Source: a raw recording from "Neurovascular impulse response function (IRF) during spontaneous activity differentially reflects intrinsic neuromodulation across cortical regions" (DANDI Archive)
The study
The authors use widefield imaging of the dorsal cortex in awake, head-fixed mice to follow spontaneous neuronal calcium, a neuromodulator (norepinephrine or acetylcholine) and haemoglobin, with pupil, whisking and body movement as arousal measures.

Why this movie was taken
It is one resting-state recording of many, not chosen for what it shows; it may be uneventful. Female Thy1-jRGECO1a mouse, windows over both hemispheres, anterior up (possibly rotated or mirrored). Left: neuronal calcium (jRGECO1a). Middle: acetylcholine (GRAB-ACh). Right: total haemoglobin (blood volume). Same field in each; grey is change from each pixel's clip median, brighter is more. Ranges: calcium -5.0 to +7.1% dF/F, GRAB -3.0 to +5.1% dF/F, haemoglobin -2.4 to +2.7 uM. 0-54 s, 181 frames, about 0.3 s apart; alternate GRAB and haemoglobin frames are interpolated. No stimulus. Pupil (median 28%) exceeds its median at 18-30 s, peaking at 36% at 22-24 s; body movement is raised at 6-12 and 16-22 s, then intermittently. Fluorescence is haemoglobin-corrected, but vessel artefacts can remain; motion and bleaching are uncorrected. Single cells are not resolved; length scale not recorded.

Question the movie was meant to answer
How do spontaneous calcium, acetylcholine and blood volume vary over space and time, and does the coupling between neuronal activity and haemodynamics depend on neuromodulation?

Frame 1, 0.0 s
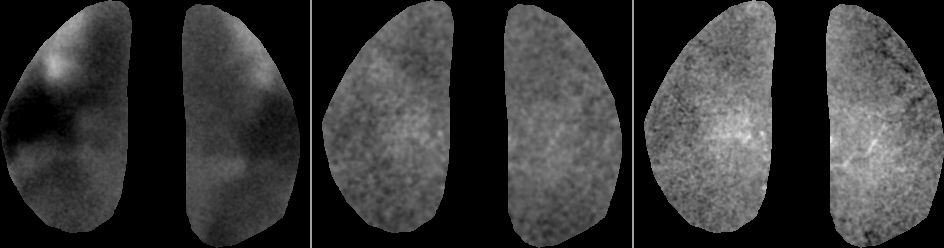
The dorsal cortex of an awake mouse is being filmed at rest through three linked signals. jRGECO1a reports calcium mainly in excitatory pyramidal neurons, summed over many cells and their processes. GRAB-ACh reports extracellular acetylcholine, supplied largely by basal forebrain axons whose release usually rises with arousal and movement. Total haemoglobin reports blood volume: in other work, active neurons and neighbouring cells dilate arterioles, so blood volume follows calcium by roughly a second. Acetylcholine can alter both neuronal firing and vessel tone, so the recording asks whether this coupling shifts with neuromodulatory state.

At the start, the mouse is still and its cortex is mostly in a quiet phase: nearly 90% of the exposed surface is more than 1% below its median calcium, deepest in lateral cortex, probably somatosensory. Only neurons in anterolateral cortex, probably frontal motor or orofacial areas, are above their median. Both hemispheres share this pattern, the active focus more strongly in one, as expected if callosal or common subcortical inputs coordinate them. Acetylcholine is near its median everywhere and shows no matching focus. Blood volume is modestly raised in posteromedial cortex and along fine vessel branches, so it does not mirror calcium at this instant; it may reflect activity before the clip, or vascular fluctuation independent of local neurons. A single frame cannot separate these.

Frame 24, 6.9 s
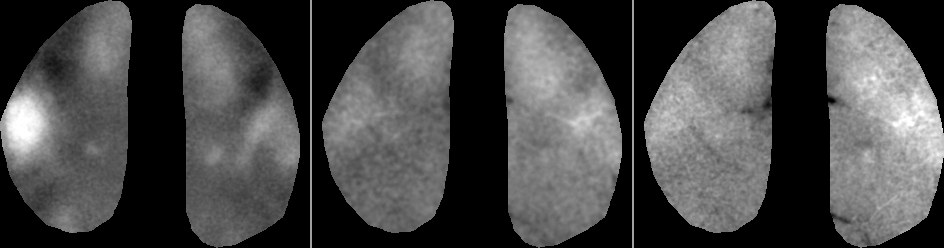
Lateral somatosensory cortex, probably whisker or face territory, has shifted from quiet to repeated bursts. Its neurons rise in both hemispheres by 0.9–1.2 s, then wax and wane within about a second, so the strong focus now present is one of several bursts rather than a slow build-up. The hemispheres are only partly matched: one dominates at 3.6 and 6.9 s, the other at 4.5 s. Shared callosal or thalamic drive plus side-specific sensory input could explain this. Anterolateral neurons flicker just as fast, between about 4% below and 4% above their median, and happen to be low now. While the mouse is still, central and medial cortex changes least.

Acetylcholine dips near 2.4 s, then stays flat until 6.6 s and begins to rise only now, in frontal and lateral cortex, as body movement and whisking begin, consistent with basal forebrain recruitment. Its vessel-shaped detail matches haemoglobin, so part may be residual blood signal or motion.

Blood volume rises laterally on both sides by 6.0–6.6 s, more in the hemisphere that burst repeatedly from 4.5 to 6.3 s, fitting delayed dilation. The opposite focus at 6.9 s is too recent to have its own vascular response.

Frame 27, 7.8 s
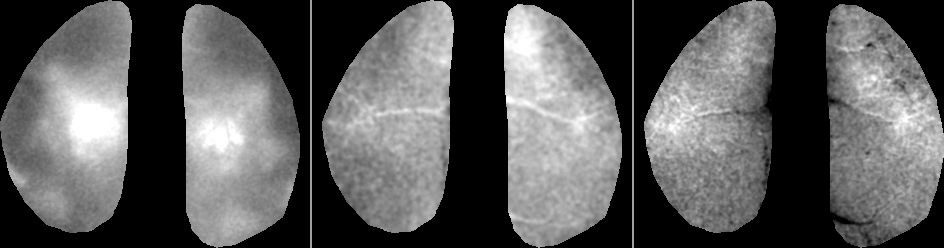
Activity has passed from lateral to medial sensorimotor cortex as the mouse moves. Lateral somatosensory neurons fall quiet within about 0.6 s. A weak, broad rise then spreads through central cortex on both sides from 7.2 s, and by 7.8 s neurons near the midline burst to about 6% above their median, almost equally in the two hemispheres. This is probably hindlimb and trunk somatosensory cortex with adjoining motor cortex, so body movement and whisking, both raised now, could drive it through motor commands and sensory feedback. At this sampling, a travelling wave and successive recruitment of separate areas look alike.

Acetylcholine rises over the whole cortex within the same 0.6 s as the medial calcium, most in medial frontal cortex and more in one hemisphere. Its spread is much broader than the calcium focus but its timing is the same, as expected if one movement-related event recruits both medial neurons and basal forebrain axons. The vessel that turns from dark to bright is probably residual blood signal or motion.

Lateral blood volume grows further by 7.8 s in the hemisphere whose lateral neurons burst at 6.9 s, about a second later. Midline tissue and large vessels instead darken abruptly, too fast for coupling and probably brain motion or venous emptying, so any early medial response is hidden.

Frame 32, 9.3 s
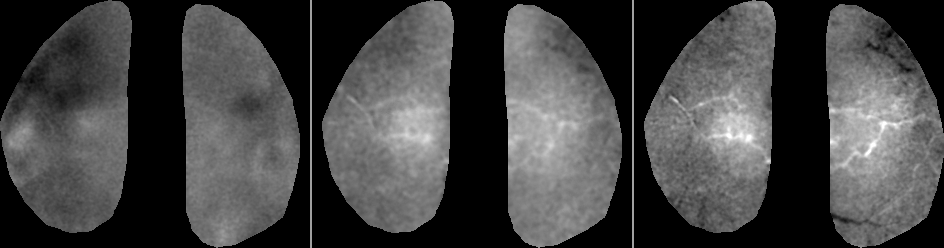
The medial sensorimotor burst has ended, and its blood-volume response is now arriving. Neurons near the midline stay strongly active in both hemispheres to 8.1 s. A smaller anterolateral focus, probably forelimb sensorimotor cortex, then peaks on both sides at about 8.4 s as medial activity halves. Medial neurons partly recover in both hemispheres at 8.7 s and persist on one side at 9.0 s. By 9.3 s calcium is low across much of frontal cortex, especially in one hemisphere. Inhibition or loss of shared drive may end the burst, or the movement itself may pause; the movement record is too coarse to tell.

Branching surface vessels, probably arteries, gain blood from 8.4–8.7 s, and by 9.0 s the medial tissue around them has filled bilaterally, about 1 s after the burst's peak. This supports delayed local dilation, while the earlier lateral response fades.

The broad GRAB-ACh rise fades from 8.4 s, with the medial calcium. Its remaining medial increase copies the haemoglobin vessels, so residual blood signal is likelier than focal acetylcholine release.

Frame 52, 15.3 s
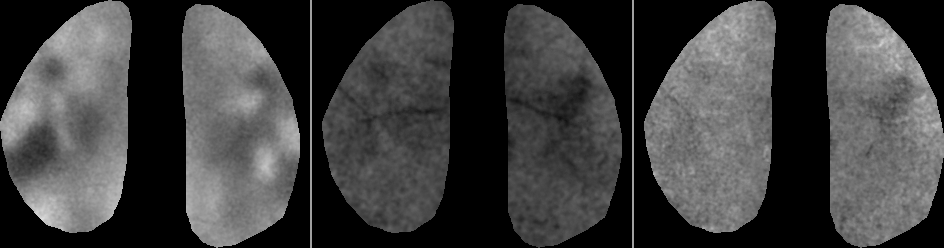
Excitatory neurons pass through a deep, shared quiet phase, a brief bilateral medial burst, and then fast patchy flicker. The quiet spreads from frontal into central and lateral cortex by 10.2 s and is deepest at 11.1–11.4 s in both hemispheres, while posterior cortex, probably visual, is back near its median by 11.4 s. Lost thalamocortical drive, local inhibition or a pause in movement could produce it. Within 0.6 s central and medial neurons then burst on both sides, peaking at 12.0 s at 3–4% above their median, and have subsided by 12.9 s. Afterwards lateral and anterolateral areas flicker. At 13.8 s lateral neurons on both sides, probably whisker somatosensory cortex, fire with a small medial frontal focus, probably whisker motor cortex, a sensory–motor pair. By 15.3 s activity is a mosaic.

GRAB-ACh falls, then rises across the cortex between 11.4 and 12.0 s, most in medial frontal cortex, together with the medial burst, and is low everywhere by 14.4–15.3 s. Lateral calcium flickers on without it, so acetylcholine goes with the medial bursts, not with cortical activity in general.

Central and medial blood volume rises on both sides by 11.4–12.0 s, then nearly all cortex loses blood to 13.8 s, central tissue less than the rest. A widespread fall after the event, with local filling on top, fits better than coupling to the calcium trough.

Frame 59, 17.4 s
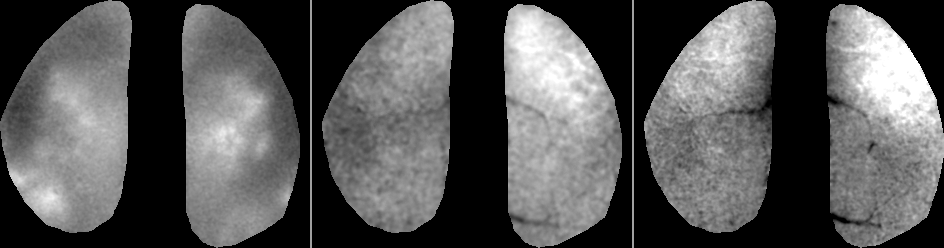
As movement resumes at about 16 s, frontal and lateral cortex become active first, and the medial burst and acetylcholine rise follow together. Anterolateral neurons dip in both hemispheres at 15.6 s, then rebound within 0.3 s. Lateral somatosensory neurons burst at 16.2 s, and one hemisphere stays broadly active to 16.8 s. By 17.4 s activity has moved to central and medial sensorimotor cortex on both sides, plus one posterolateral focus, leaving frontal neurons quiet. Motor commands and returning sensory input could drive this sequence.

Frontal blood volume climbs from 15.6–16.2 s, most in the hemisphere with the broader calcium rise, and is very high at 17.4 s as local calcium falls, fitting delayed dilation. Its extent suggests arousal-related vascular drive as well.

GRAB-ACh is little changed at 16.2–16.8 s, when its slight frontal rise copies haemoglobin, then climbs clearly by 17.4 s with the medial burst, most in frontal cortex of that same hemisphere, where branching detail may be partly residual blood signal. Posterior GRAB-ACh also rises where blood volume barely changes, making widespread basal forebrain release more credible. Sharp dark vessels may reflect brain motion.

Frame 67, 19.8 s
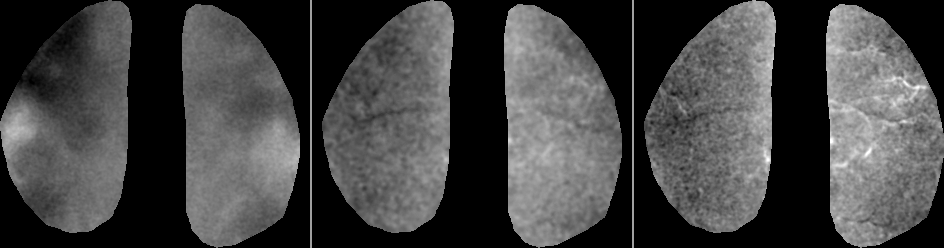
Central sensorimotor cortex finishes its movement-related activity, frontal cortex of one hemisphere falls quiet, and activity returns to lateral somatosensory cortex. Medial neurons dip at 18.0 s and burst again on both sides at 18.3–18.6 s, to about 5%. The pattern differs between hemispheres: central neurons form the brighter focus on one side, while a compact anterolateral focus, probably forelimb cortex, peaks opposite at 18.6 s. All weaken from 18.9 s. Frontolateral calcium has collapsed on the latter side by 19.5 s, then lateral neurons activate modestly in both hemispheres at 19.8 s. Circuit-level loss of drive or local inhibition could shape the dip.

GRAB-ACh stays broadly high to 18.9 s, including posterior cortex where blood volume changes little, supporting real release. It falls by 19.8 s as medial calcium does, although the pupil is now above its median, so acetylcholine does not simply track pupil size.

Frontal tissue loses its large blood-volume rise from 18.6 s, following the earlier calcium decline. Medial tissue fills strongly in both hemispheres by 19.2 s, 0.6–0.9 s after the medial burst, consistent with delayed dilation, and surface branches stay bright. Vessels switching from dark to bright may partly reflect motion.

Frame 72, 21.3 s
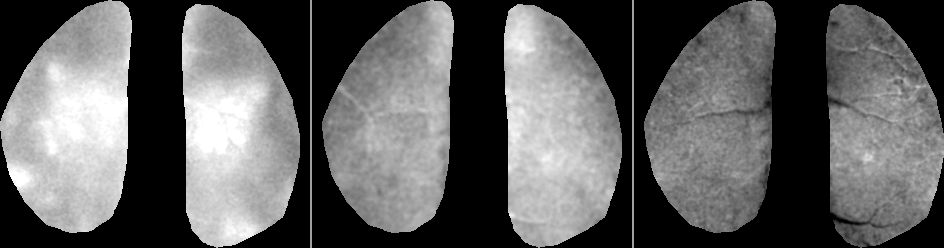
Excitatory neurons go from a brief lull to the strongest bilateral sensorimotor burst so far. Lateral somatosensory activity shrinks by 20.1 s while most cortex stays quiet. At 20.4 s central and medial areas switch on in both hemispheres within one frame, so common thalamic or callosal drive is likelier than slow local spread. Separate lateral patches wax and wane, and a posterolateral focus, probably higher visual or auditory cortex, persists on one side. By 21.3 s central and medial calcium is nearly 7% above its median and calcium is raised almost everywhere, least in frontal cortex. Movement and whisking are both high and may supply motor and sensory drive.

GRAB-ACh jumps by 20.4 s, together with the medial activation and strongest in medial frontal cortex of one hemisphere, then stays broadly raised as the pupil nears its peak. Blood volume rises only slightly and in a different pattern, so real acetylcholine release is credible; at this sampling neither signal can be said to lead.

Frontal and midline tissue loses blood by 21.3 s while neurons there are active. The midline part darkens abruptly with its large vessels, as in the earlier movement bursts, and these are oppositely signed in places in GRAB-ACh, suggesting motion, venous emptying or imperfect correction rather than a response to the earlier quiet.

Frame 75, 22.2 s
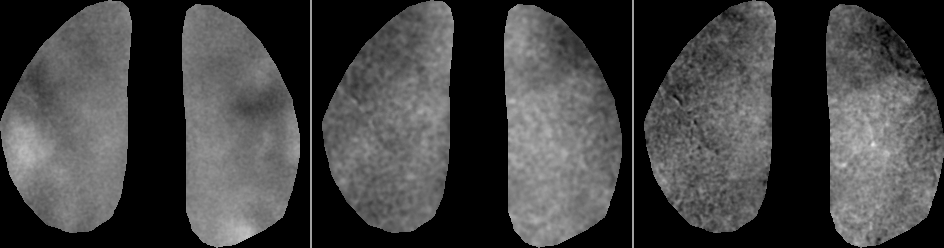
The bilateral sensorimotor burst decays, and its vascular response begins. Central and medial calcium falls steadily in both hemispheres, from nearly 7% at 21.3 s to about 5% at 21.6 s, 3% at 21.9 s and 1% at 22.2 s, leaving compact foci in anterolateral and lateral cortex of one hemisphere at 21.6 s. Because jRGECO1a itself takes a fraction of a second to decay, firing probably stopped almost together on both sides, through lost shared drive or recruited inhibition. By 22.2 s lateral sensorimotor patches dip in both hemispheres, while lateral neurons just behind the dip activate on one side and a posterior, probably visual, focus persists on the other.

GRAB-ACh peaks at 21.6 s, broadly and most along the medial frontal cortex of both hemispheres, then falls by 22.2 s with the calcium, as the pupil peaks. This suggests brief release, although bright GRAB lines over dark haemoglobin vessels show some artefact.

Central tissue gains blood by 22.2 s, mainly in one hemisphere, while its frontal cortex stays low. That boundary resembles the burst's frontal edge about 1 s earlier, fitting delayed local dilation.

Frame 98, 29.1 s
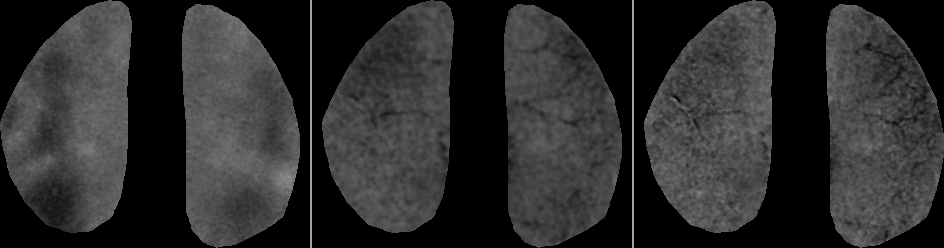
Excitatory activity moves through paired cortical areas while the mouse is still, then becomes a bilateral medial burst when it moves. Lateral somatosensory neurons fire on one side at 23.4 s while sensorimotor cortex opposite is deeply quiet. Both anterolateral cortices, probably orofacial motor areas, are strongly active at 24.6 s. At 26.7 s they are silent, while both lateral somatosensory areas burst together with small medial frontal foci, probably whisker sensory and motor cortex. By 27.3–27.6 s central and medial neurons burst on both sides, to 3–5%, as body movement rises; they subside through 28.2 s, and lateral and posterior cortex is quiet by 28.8–29.1 s.

Acetylcholine is lowest at 24.6 s, just after the pupil peak, while anterolateral neurons fire. Its darkest patches overlap low blood volume, so their depth is uncertain. GRAB-ACh then climbs from 27.0 s to a broad peak at 27.6 s with the medial burst, strongest in medial frontal cortex and unlike haemoglobin, making release credible.

Blood volume dips at 24.6 s, then rises widely at 25.8 s, prominently in anterolateral tissue about 1.2 s after its burst, fitting delayed dilation plus a global component. Midline vessels darken at 27.6 s, probably motion. Lateral tissue is then about 0.5 µM above the cortical mean on both sides, about 1 s after the lateral burst, so a response exists but is masked by the global fall that continues to 28.8 s.

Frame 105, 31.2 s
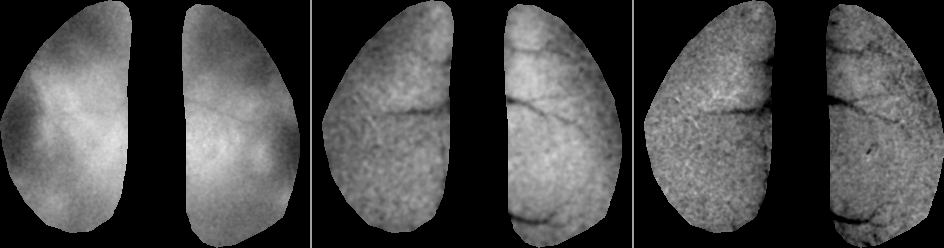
Excitatory activity passes from lateral to central cortex, then becomes a broad medial burst as movement and whisking rise again. Anterolateral neurons fire in one hemisphere at 29.4 s, followed at 29.7 s by compact lateral foci on both sides, probably orofacial or whisker somatosensory cortex. A central focus, probably forelimb cortex, appears on the first side at 30.0 s and dims by 30.6 s, when frontolateral neurons are deeply quiet in both hemispheres and one small lateral area fires. Central foci return on both sides at 30.9 s. By 31.2 s central and medial neurons are active bilaterally, while far lateral cortex is quiet. Shared thalamic or callosal drive could synchronise this last step.

Acetylcholine stays low until 30.0 s, then rises widely to 31.2 s with the medial burst, including posterior cortex, but more in one hemisphere. The pupil is no longer above its median, so acetylcholine goes with movement rather than pupil size here.

Blood volume peaks bilaterally at 30.6 s, before the medial burst and too broadly for the one-sided foci alone, suggesting a global component, then falls as acetylcholine rises. That opposition supports release, although midline vessels switching from bright to dark within 0.6 s suggest motion.

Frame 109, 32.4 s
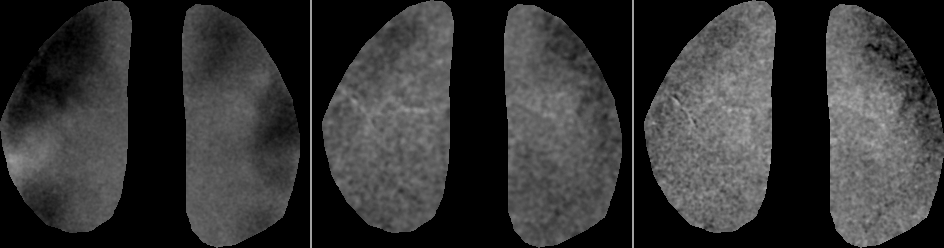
Excitatory neurons leave the medial burst through brief lateral and posterior activations, then much of frontolateral cortex falls quiet. Medial calcium drops sharply by 31.5 s in both hemispheres, suggesting loss of shared drive or recruited inhibition. A posterolateral focus, probably visual or auditory cortex, persists on one side to 31.8 s, then becomes a trough by 32.1 s as lateral somatosensory neurons just ahead of it activate. By 32.4 s that lateral focus survives while frontolateral neurons in the same hemisphere are deeply suppressed; opposite, lateral cortex is the quietest region. Local or one-sided inputs therefore outlast the bilateral event.

GRAB-ACh falls from its broad high, lingering in medial frontal cortex of one hemisphere until 31.8 s, consistent with brief release and clearance.

Central blood volume peaks bilaterally at 31.8 s, fitting delayed dilation, but sits ahead of the strongest medial calcium and soon fades, so the match is partial. Frontolateral blood then drops on one side. Vessels turning from dark to bright in both GRAB and haemoglobin suggest motion.

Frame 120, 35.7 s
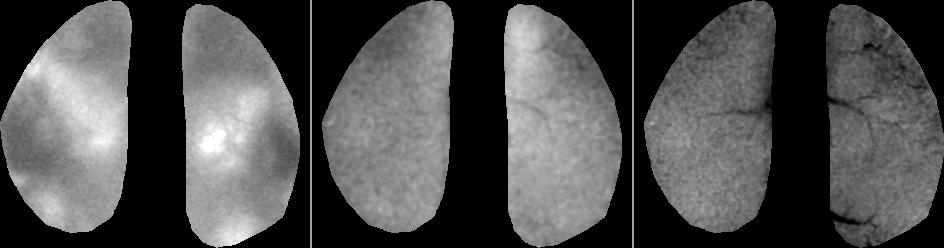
Sensorimotor cortex again passes from lateral to medial activity, now with a strong acetylcholine rise as movement and whisking increase. Central and lateral neurons in one hemisphere activate weakly at 33.0 s. By 33.6 s activity has moved to the far lateral and anterolateral cortex of both hemispheres, probably orofacial areas, more strongly on that side. Most frontal and central neurons are quiet by 34.2 s. At 34.5 s medial neurons switch on briefly in both hemispheres, more on one side, while frontolateral cortex sinks further, and at 34.8 s compact lateral foci fire on both sides as medial activity lapses. Medial neurons return at 35.1 s and burst fully, to about 5%, by 35.7 s, along an oblique strip, probably limb and trunk sensorimotor cortex, around quieter lateral somatosensory areas, with posterior foci. Redirected drive or local inhibition, rather than one global state, could produce these switches.

GRAB-ACh is lowest at 34.8 s, then rises broadly by 35.4 s, most in medial frontal cortex of one hemisphere. A small medial event precedes this rise but the full burst peaks after it, so their order does not say which, if either, drives the other.

Tissue blood volume falls by 0.6–0.9 µM to 35.4 s as the burst builds, deepest at the midline, so dilation is delayed or opposed. Vessels turning dark suggest motion or venous emptying.

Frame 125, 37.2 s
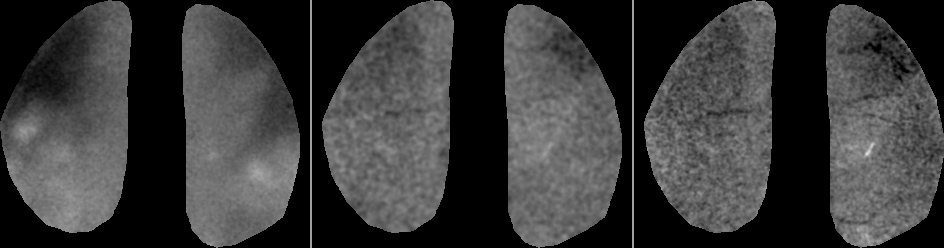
Excitatory activity runs from medial back to lateral cortex, reversing the preceding sequence, then frontolateral neurons shut down. The medial sensorimotor burst weakens within 0.3 s in both hemispheres as far lateral and anterolateral neurons, probably orofacial areas, activate, mostly on one side. Posterolateral cortex dips on that side by 36.3 s and on both by 36.6 s, but partly recovers as frontolateral neurons fall quiet from 36.9 s. By 37.2 s that trough is deep on one side and weaker, more lateral opposite, while small lateral somatosensory foci fire behind both. Paired foci suggest shared thalamic or callosal drive; local inhibition or lost input could deepen the trough.

GRAB-ACh stays high in medial frontal cortex to 36.0 s, then declines with medial calcium, consistent with brief release and clearance. Its lateral frontal low and bright lines partly copy haemoglobin vessels.

Central and medial tissue on both sides holds about 0.3–0.5 µM more blood than the cortical mean by 36.6 s, about 0.9 s after the burst, while frontal tissue stays low, favouring delayed dilation on a falling background. A short bright vessel could be arteriolar filling or motion.

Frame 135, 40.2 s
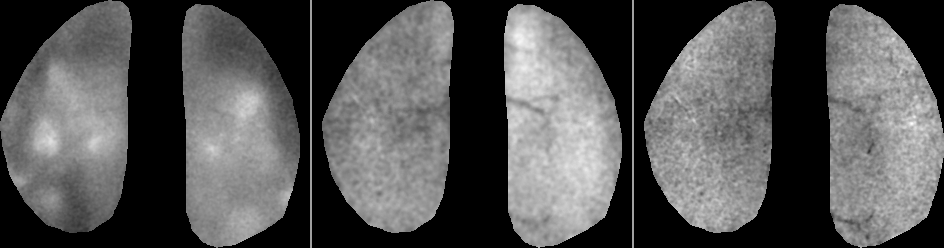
Excitatory neurons swing from a shared lateral burst to a one-sided silence and rebound, then a bilateral medial rise. Far lateral and anterolateral areas, probably orofacial, fire bilaterally at 38.1–38.4 s while posterior midline cortex is quiet. By 39.3 s sensorimotor neurons in one hemisphere are deeply suppressed, yet far lateral neurons opposite remain active. Within 0.3 s the suppressed side produces one of the clip's strongest bursts, from lateral somatosensory into frontal cortex. Rebound from inhibition or one-sided sensory input could explain it; callosal coupling did not impose a match. From 39.9 to 40.2 s central and medial neurons are active in both hemispheres, at about 3%, with compact foci on each side.

GRAB-ACh is lowest at 39.0 s and rises clearly between 39.6 and 40.2 s, most in the previously bursting hemisphere and its medial frontal cortex. It therefore accompanies the bilateral medial activity, as whisking increases, rather than the one-sided lateral burst. This side's repeated dominance may reflect sensor expression.

Anterolateral and frontal tissue gains blood by 39.6–40.2 s, about 1.2–1.8 s after the bilateral burst, fitting delayed dilation. Lateral tissue of the strongly bursting side also begins to fill by 40.2 s, well above its partner.

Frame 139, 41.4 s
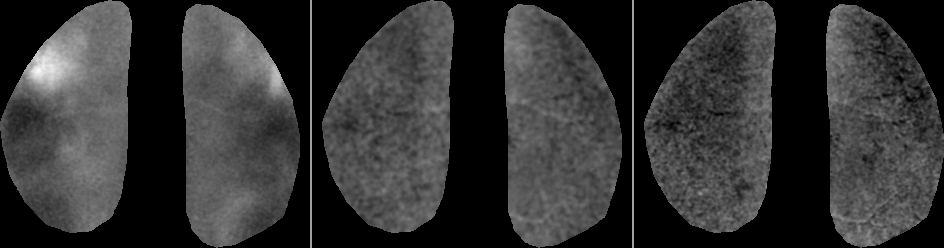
Excitatory activity in anterolateral and lateral cortex flips within 0.3 s. The paired central foci fade by 40.5 s on one side; opposite, a central focus lingers and a posterior, probably visual, area fires to 40.8 s. Lateral somatosensory neurons then activate, mainly in the first hemisphere, as anterolateral cortex sinks bilaterally by 41.1 s. At 41.4 s anterolateral neurons, probably orofacial motor, burst on both sides, more strongly in that hemisphere, while lateral somatosensory cortex behind becomes a trough. Shared drive with mutual or feedforward inhibition could produce this switch, but so could independent inputs.

Lateral tissue and vessel branches stay filled with blood to 40.8 s in the hemisphere that burst at 39.6 s, so that response spans about 0.6–1.2 s after the burst, supporting delayed dilation.

GRAB-ACh declines steadily with the medial activity, so the anterolateral burst occurs as acetylcholine falls. Blood volume also drops widely by 41.4 s, too quickly and broadly for local coupling alone, so a global vascular component or motion may contribute to both decreases.

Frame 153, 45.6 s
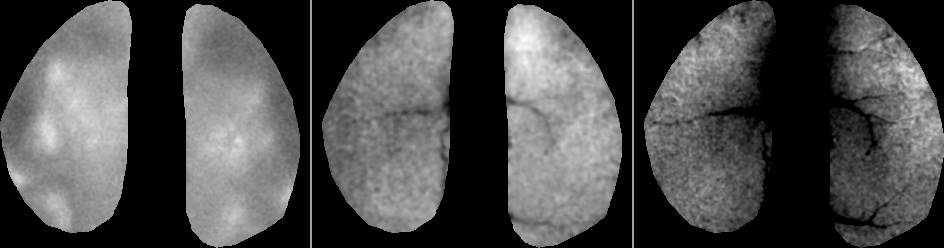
Excitatory neurons run through another lateral-to-medial sequence, with acetylcholine rising near its end. Lateral somatosensory neurons burst on one side at 42.0 s while the anterolateral area just active there becomes a trough, repeating the alternation at 41.4 s. Far lateral areas on both sides then fire by 43.5 s, with posterior, probably visual, cortex deeply quiet in one hemisphere. Both anterolateral cortices, probably orofacial motor, burst very strongly at 45.0 s. By 45.6 s they are quiet and central and medial neurons are broadly active, suggesting shared drive redirected between areas.

GRAB-ACh is lowest around 42.0–42.9 s, begins rising by 45.0 s and is high at 45.6 s, again most in medial frontal cortex of one hemisphere. Acetylcholine therefore did not trigger the lateral bursts, but may support the medial one.

Blood volume recovers from 42.9 s and peaks widely, especially frontally, at 45.0 s, fitting delayed dilation plus a global component. Midline tissue and large vessels then darken abruptly while neurons there are active, so brain motion or venous emptying is likelier than local coupling, and nearby GRAB detail is less certain.

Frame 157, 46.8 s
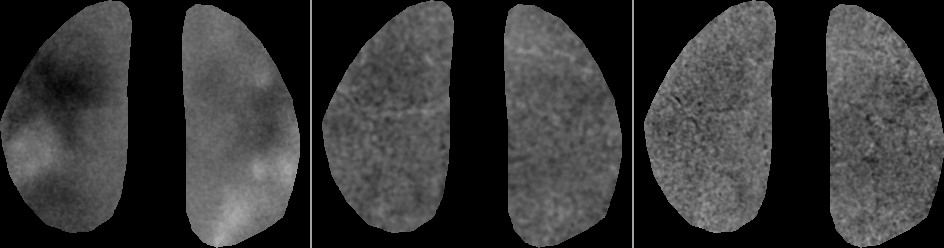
Excitatory neurons end the medial burst bilaterally, and frontolateral cortex in one hemisphere then shuts down. Activity narrows to paired central-medial areas by 46.2 s, with a quiet lateral band around them, and breaks into small foci by 46.5 s. A slight frontolateral dip then becomes a deep trough within 0.3 s, while lateral somatosensory neurons just behind it activate. Opposite, the trough is weaker and more lateral, with lateral and posterior, probably visual, neurons active. This repeats the earlier front-back alternation; recruited inhibition or lost one-sided drive could produce it.

GRAB-ACh falls steadily to low levels, lingering until about 46.5 s in medial frontal cortex of the hemisphere without the deep trough. Falling acetylcholine could favour the shutdown, but its broad decline cannot explain the trough's sharp boundaries.

The dark midline vessels return to baseline by 46.2 s, a speed favouring motion over local coupling. Central tissue shows no clear filling by 46.8 s, so dilation to the medial burst is delayed, weak or masked by the wider fall in blood volume.

